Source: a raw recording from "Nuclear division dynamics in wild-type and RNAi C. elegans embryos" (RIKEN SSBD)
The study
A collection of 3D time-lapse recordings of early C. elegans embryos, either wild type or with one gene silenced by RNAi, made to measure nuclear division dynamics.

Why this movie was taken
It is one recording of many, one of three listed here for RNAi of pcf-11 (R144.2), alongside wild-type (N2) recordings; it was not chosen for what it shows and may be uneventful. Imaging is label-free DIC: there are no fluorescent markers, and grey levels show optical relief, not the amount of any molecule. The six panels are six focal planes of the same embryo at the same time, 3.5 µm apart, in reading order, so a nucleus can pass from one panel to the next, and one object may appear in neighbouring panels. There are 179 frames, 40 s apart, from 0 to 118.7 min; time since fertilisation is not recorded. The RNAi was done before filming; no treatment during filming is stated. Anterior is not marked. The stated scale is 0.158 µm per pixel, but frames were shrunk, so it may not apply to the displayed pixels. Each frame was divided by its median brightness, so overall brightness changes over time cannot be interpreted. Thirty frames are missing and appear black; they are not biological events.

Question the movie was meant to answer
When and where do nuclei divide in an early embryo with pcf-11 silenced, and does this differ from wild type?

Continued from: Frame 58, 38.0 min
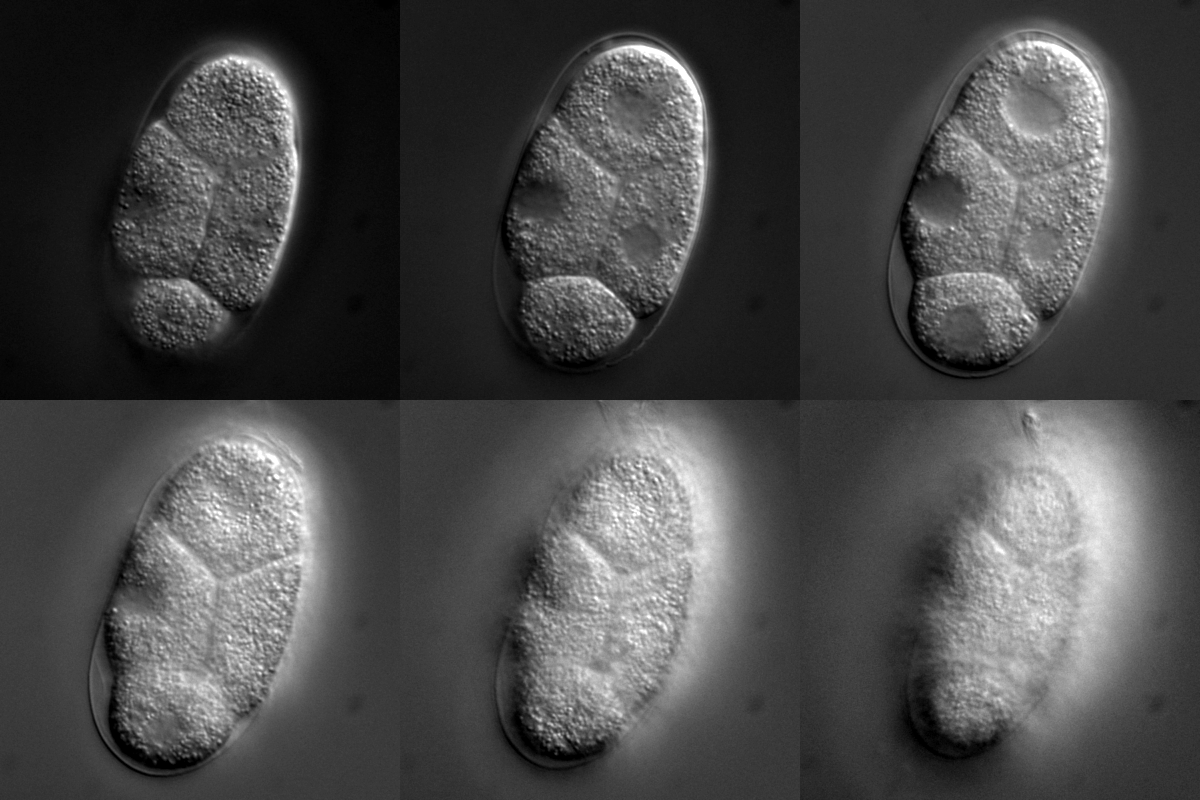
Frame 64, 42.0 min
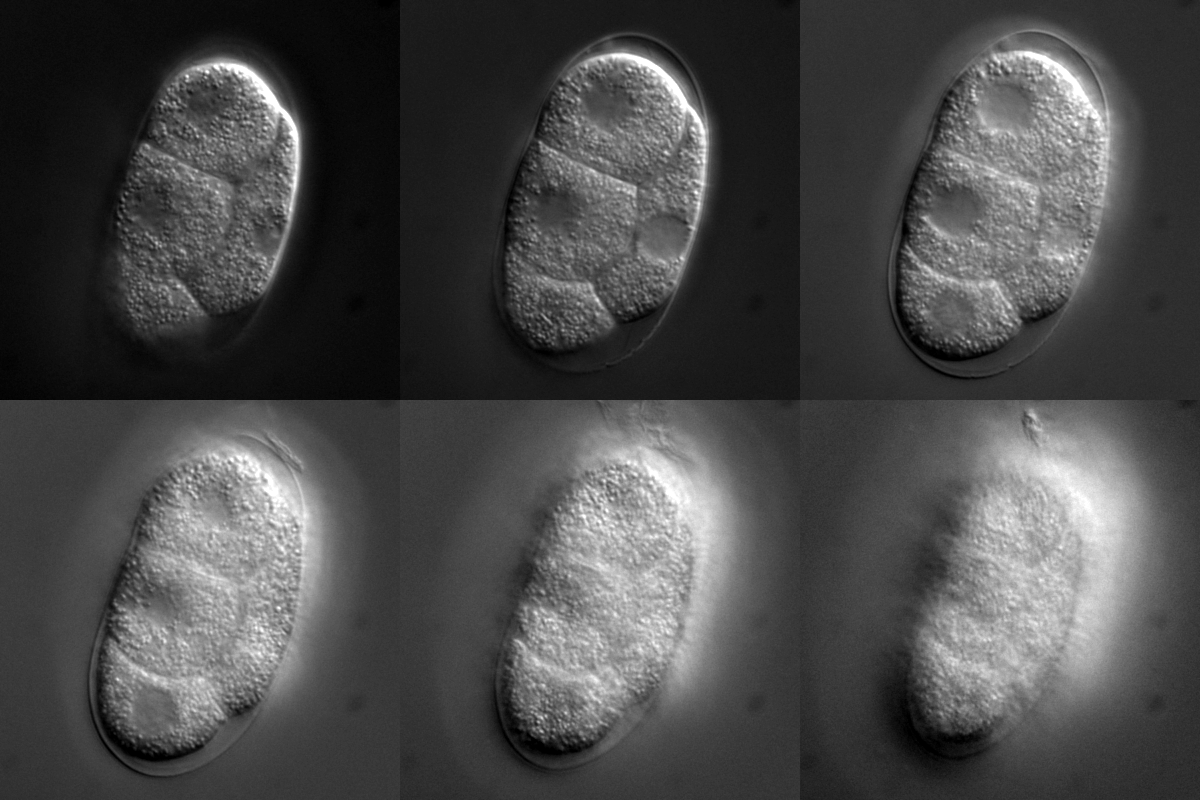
The four cells are still in interphase and are rearranging against one another, with no third-round envelope breakdown yet. EMS extends anteriorly along its ventral side: by 42.0 min a wedge of it lies between ABa's flank and the eggshell, most clearly in the upper planes. This may be an active, actin-driven protrusion, but ABa rounding and withdrawing from the anterior eggshell could also let EMS slide in passively.

ABp's nucleus returns from the dorsal surface to mid-cell, so its earlier excursion was temporary; centrosomal centring by dynein before spindle assembly is a likely cause. EMS's nucleus does the reverse, reaching the ventral surface by about 41 min. ABp and P2 fill much of their dorsal-posterior gap with the eggshell, while a gap opens on P2's other side, so cells are shifting as a group, with some tilting between planes.

Nuclear outlines remain smooth, and nothing yet separates this from normal development. ABa and ABp should enter mitosis first.

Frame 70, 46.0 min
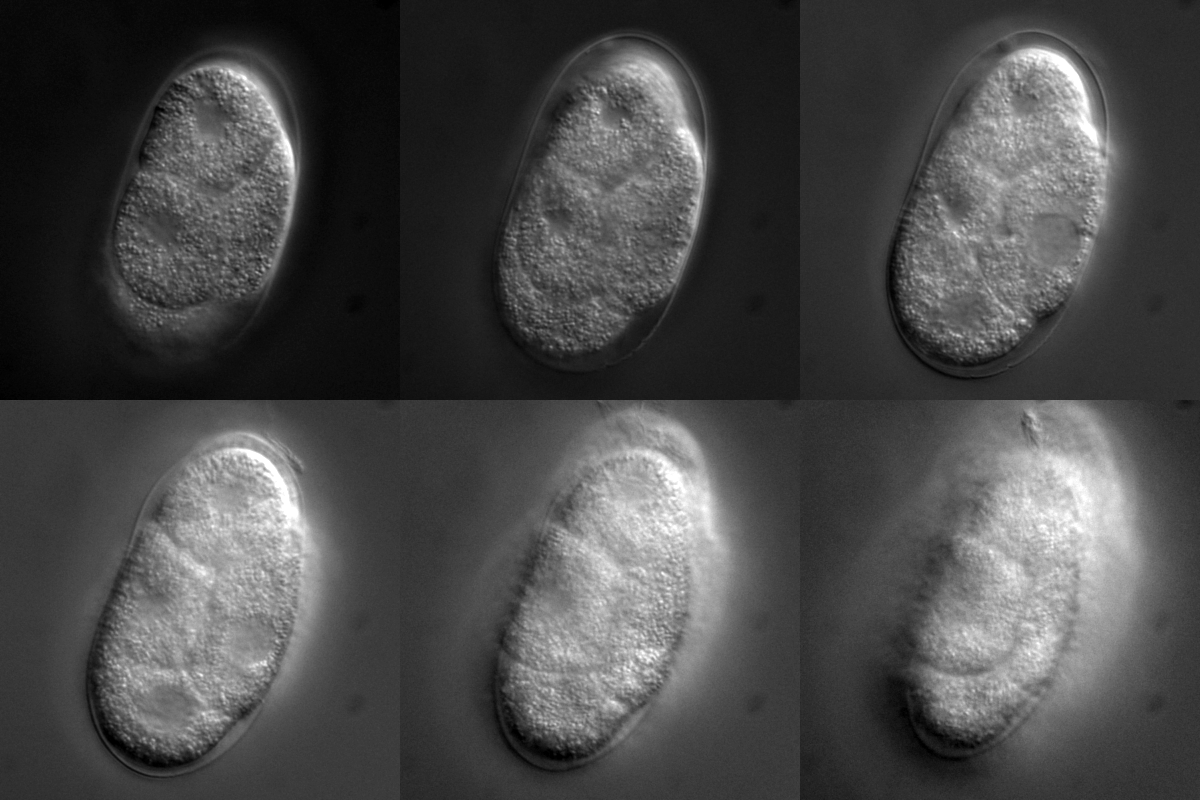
ABa and ABp have entered mitosis together, ahead of EMS and P2, as expected. Their nuclei are still readable at 42.7 min, then shrink and lose their smooth outlines by about 44.0 min, fitting near-synchronous envelope breakdown. ABp's return to mid-cell therefore immediately preceded spindle assembly.

This AB cycle, from AB's breakdown at 25–26 min to its daughters' at about 44 min, lasts about 18 min. A second pcf-11 RNAi embryo filmed the same day takes about 17, whereas three wild-type recordings in the collection take about 13–14. The cycle is thus slower than in those controls, but temperature is unrecorded, so pcf-11 loss cannot be named as the cause.

By 46.0 min each AB daughter has a compact yolk-poor patch in the upper planes and another in deeper planes, with more granular cytoplasm between. These are probably the two spindle-pole regions of anaphase spindles running through the stack, along the presumed left–right axis used in wild type. ABp also swells into the deepest plane as a dome pressing against P2, consistent with cell rounding and elongation along that axis. No completed furrow is visible.

EMS and P2 keep nuclear outlines, EMS's now deeper, so its neighbours' shape changes have probably displaced it. The inherited AB-before-P1 lag persists.

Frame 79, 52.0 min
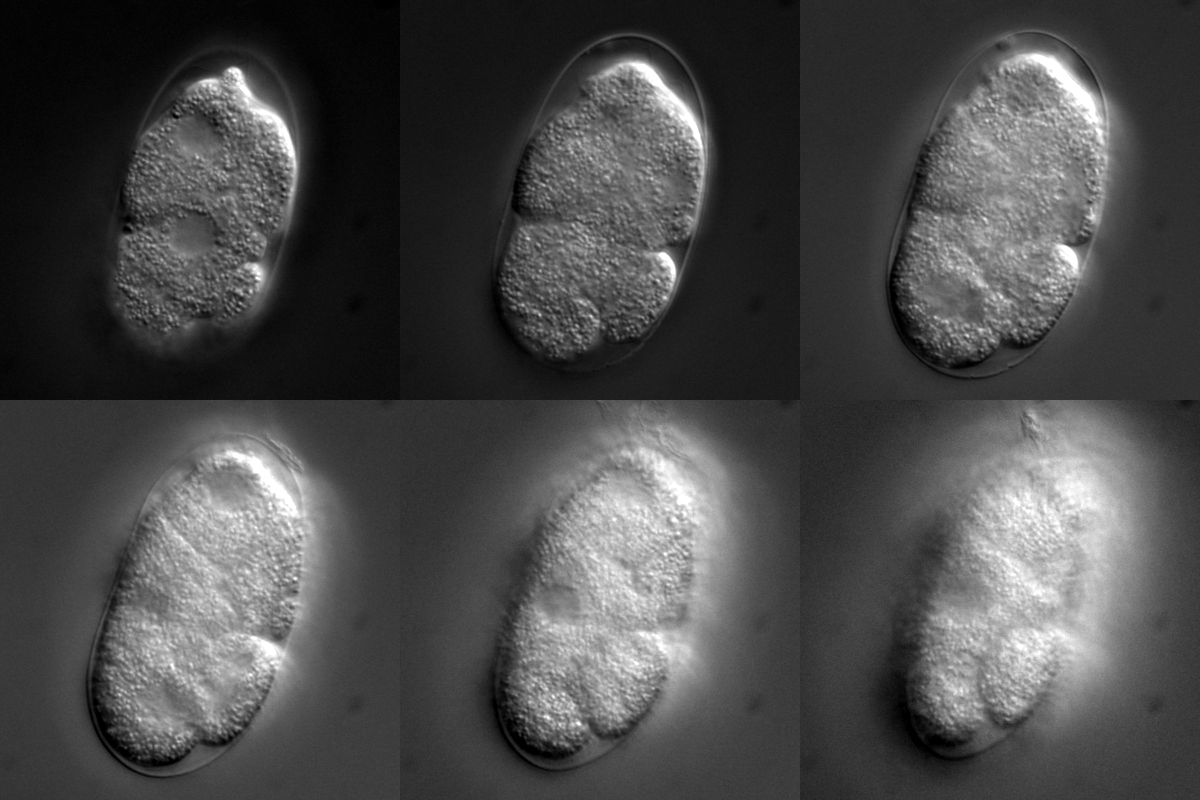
EMS divides while ABa and ABp finish their division, bringing the embryo to about seven cells, with P2 again last. Four yolk-poor nuclei have re-formed by 52.0 min: one anterior and one mid-embryo in the uppermost plane, and a similar pair in deeper planes. The uppermost nuclei lie somewhat more posterior, resembling the left–right skew of wild-type AB daughters; calling its handedness depends on viewing direction.

EMS still shows a rounded nuclear area at 46.7 min but not at 49.3 min. A ventral notch appears by 50.7 min and is a deep cleft by 52.0 min, separating presumptive MS anteriorly from a smaller E beside P2. Abscission is not resolved. In wild type, P2's MOM-2/Wnt and MES-1/SRC-1 signals orient this spindle toward P2; the cleft's position suggests that orientation is preserved.

P2's nucleus is crisp at 50.7 min and blurred by 52.0 min, so it is probably entering mitosis. This order is still wild-type-like despite pcf-11 RNAi.

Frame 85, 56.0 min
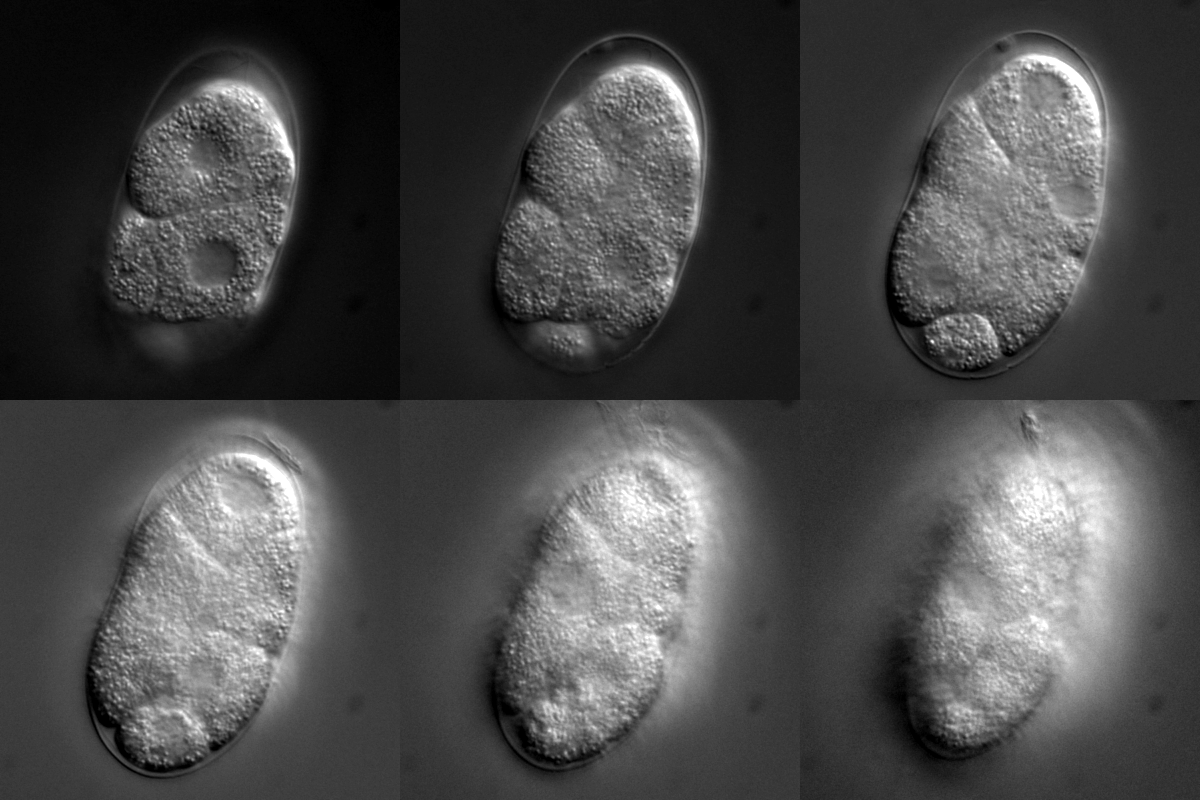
P2 divides last, completing the eight-cell embryo and keeping the wild-type-like order despite pcf-11 RNAi. Its yolk-poor area lengthens by 53.3 min, a furrow bites near the posterior pole at about 54.0 min, and a boundary isolates a small polar cell by 54.7–55.3 min, though abscission is not resolved. That small cell is presumptive P3, touching E, and the larger dorsal sister is presumptive C. In wild type, P2 reverses its PAR polarity through MES-1/SRC-1 signalling at the EMS/E contact, so the germline daughter forms on that side; the size and position here suggest this still works.

MS and E now have readable nuclei, and their deep ventral cleft closes to a shallow dent as they press together, probably through cadherin adhesion and relaxing cortices.

The four AB daughters keep intact nuclei. The uppermost pair shifts posteriorly while the deeper pair moves little, strengthening the left–right skew, probably by cortical actomyosin flow or crowding from neighbours.

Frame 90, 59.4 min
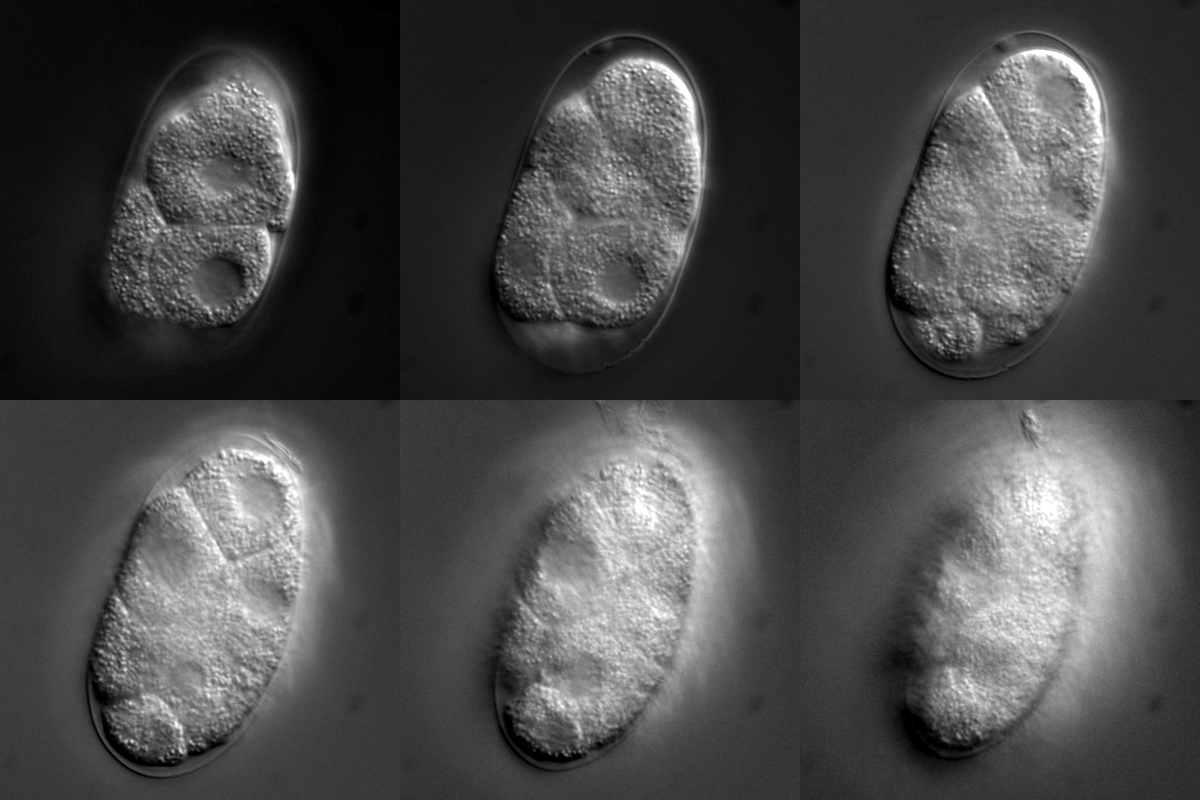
The eight-cell embryo spends this interval in interphase or early mitotic preparation, with its cells pressing into closer contact and no new cytokinesis. The first to approach mitosis is probably the upper ABa daughter: its rounded nuclear area stretches into a lens by 58.7–59.4 min. That could reflect late prophase, with centrosomes at opposite sides, or simply tilt through the focal plane; envelope breakdown is not clear. The upper ABp daughter and the deeper anterior AB daughter still have smooth nuclei, so the AB round has not visibly begun as a group.

Boundaries around the AB daughters straighten, and three-cell junctions sharpen by 58.0 min, consistent with cadherin adhesion and relaxed cortices after division. The upper pair stays more posterior, so the left–right skew persists.

P3 becomes less prominent in the upper planes, while its rounded body and nucleus clear in deeper ones, suggesting that it is being displaced by its neighbours. C's nucleus is now readable. No pcf-11 defect is evident.

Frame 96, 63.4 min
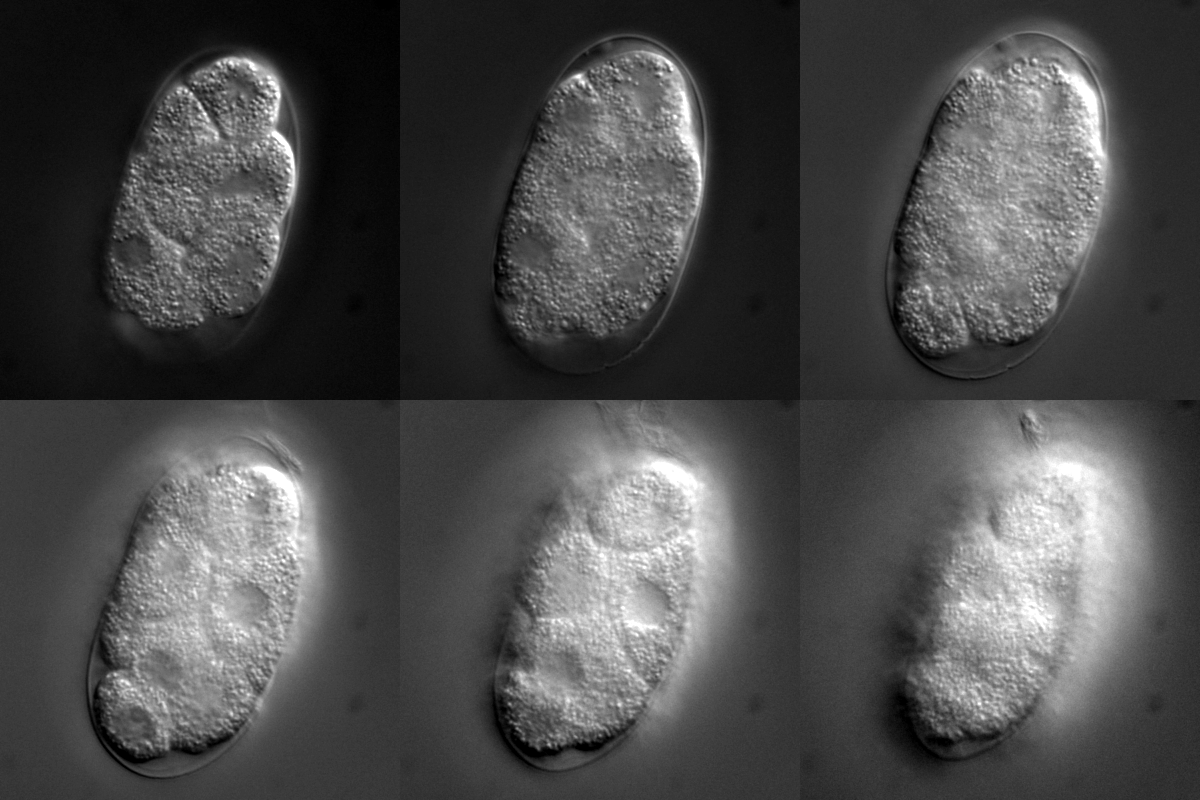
The four AB granddaughters have entered their next mitosis while MS, E, C and P3 remain in interphase, so AB cells lead again. At 60.0 min three AB nuclei can still be made out, but the lens-shaped one in the upper ABa daughter has softened, pointed ends, so that cell may be the first to break down its envelope. By 63.4 min ragged yolk-poor patches replace the AB nuclei, placing most of the breakdown within the missing interval. The gap from the previous AB breakdown is roughly 16–20 min, close to this embryo's preceding AB cycle of about 18 min.

The deeper anterior AB cell swells into a rounded dome in deeper planes, and the anterior upper surface gains a sharp cleft. Rising cortical tension and spindle elongation through the stack probably push these cells past one another. The cleft could be an early furrow or a boundary between neighbours; completed cytokinesis is not clear. MS's nucleus moves inward from the ventral edge, by centring or displacement.

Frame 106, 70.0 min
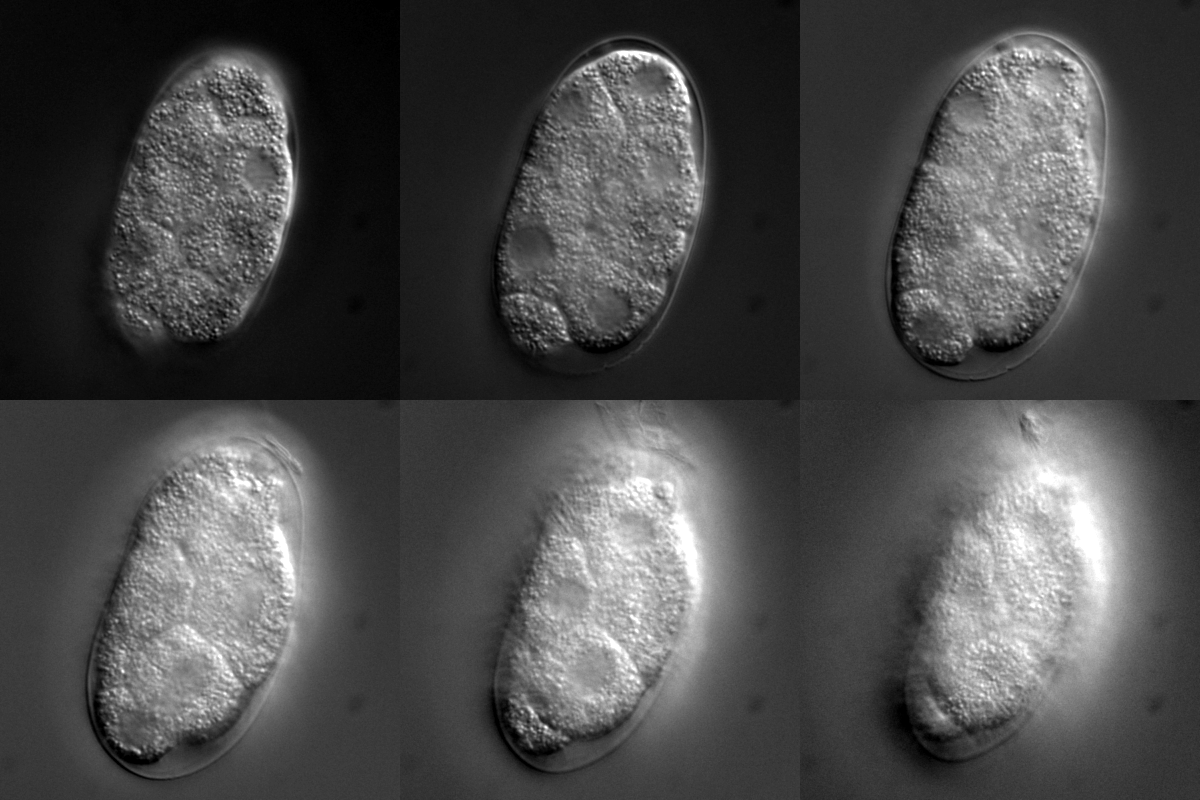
The AB lineage completes its division, taking the embryo to about 12 cells, and MS now leads the P1-derived cells into mitosis. The cleft between the anterior cells becomes a full boundary by 65.4 min. By 66.7 min the ragged AB patches have given way to small, smooth nuclei, including a pair flanking that boundary, which favours a new furrow over an old cell border. Not all eight AB nuclei can be traced. The deep anterior dome flattens as these cells relax after mitosis and spread against their neighbours.

MS, on the ventral side, has a clear nucleus at 66.7 min that pales by 68.7 min and is gone by 70.0 min, so its envelope has probably broken down. E, the large deep cell beside P3 that can be followed from its birth, rounds up around an enlarged but still sharp nucleus, probably preparing for mitosis. C keeps a clear nucleus on the dorsal side. P3 shifts back toward the upper planes.

MS ahead of E is the wild-type order. A sharper test of pcf-11 loss is the E daughters: in other embryos, blocking zygotic transcription makes them divide too early.

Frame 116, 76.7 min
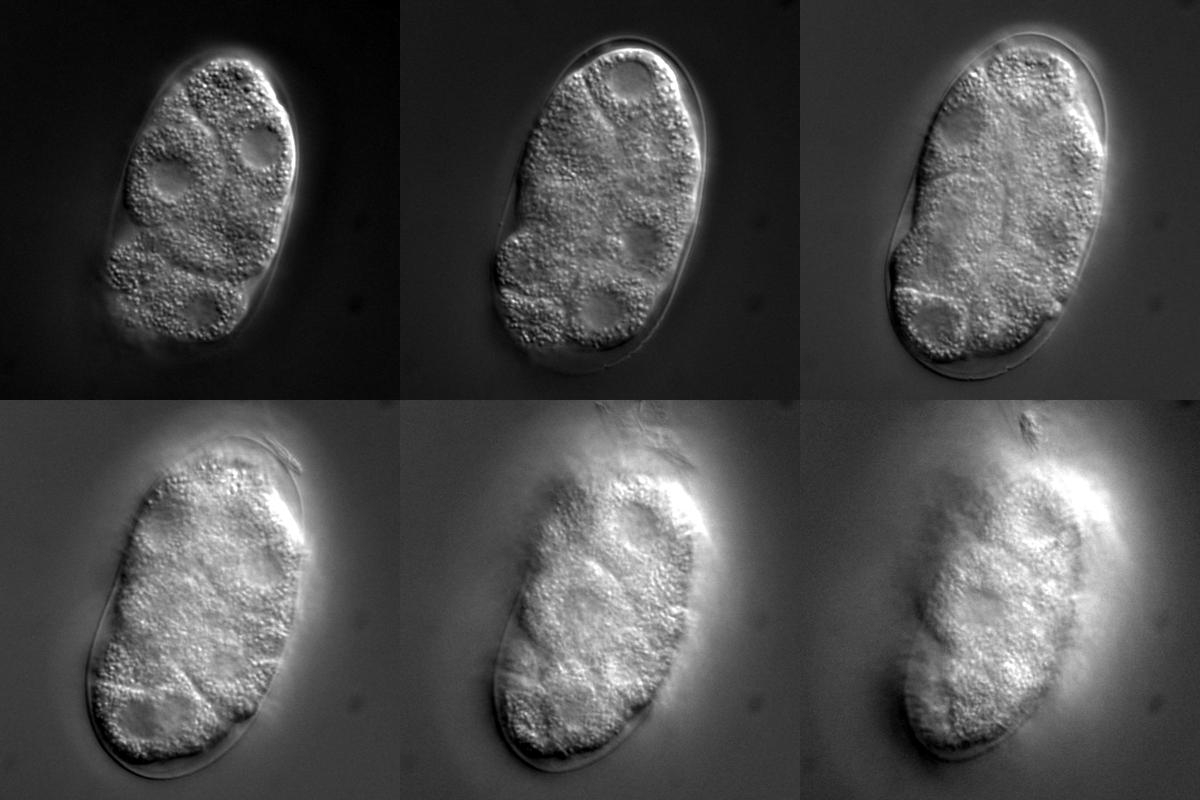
MS, E and then C divide while the AB cells are back in interphase and P3 waits. A deep ventral cleft opens by 71.4 min and largely fills by 75.4 min; a re-formed nucleus lies in the cell just anterior to it and another appears in a rounded ventral cell of an upper plane by 72.0 min, fitting the two MS daughters. The cleft therefore probably marks rounded MS and E cells drawing apart, then relaxing and re-adhering.

E loses its nuclear outline between 70.7 and 71.4 min, lies stretched obliquely at 72.0 min, and by 72.7 min a constriction divides it into a more anterior, ventral daughter, Ea, and a posterior one, Ep. C, on the dorsal side just anterior to P3, rounds up around a clear nucleus until 75.4 min. By 76.7 min that nucleus is replaced by a diffuse yolk-poor area beside a dorsal notch, fitting mitosis; a completed furrow is not resolved.

Several AB nuclei are large and smooth, and P3 keeps its nucleus. MS before E before C, with P3 last, is the wild-type order, so neither the lineage asynchrony nor the unequal early fates it depends on are obviously disturbed by pcf-11 RNAi.

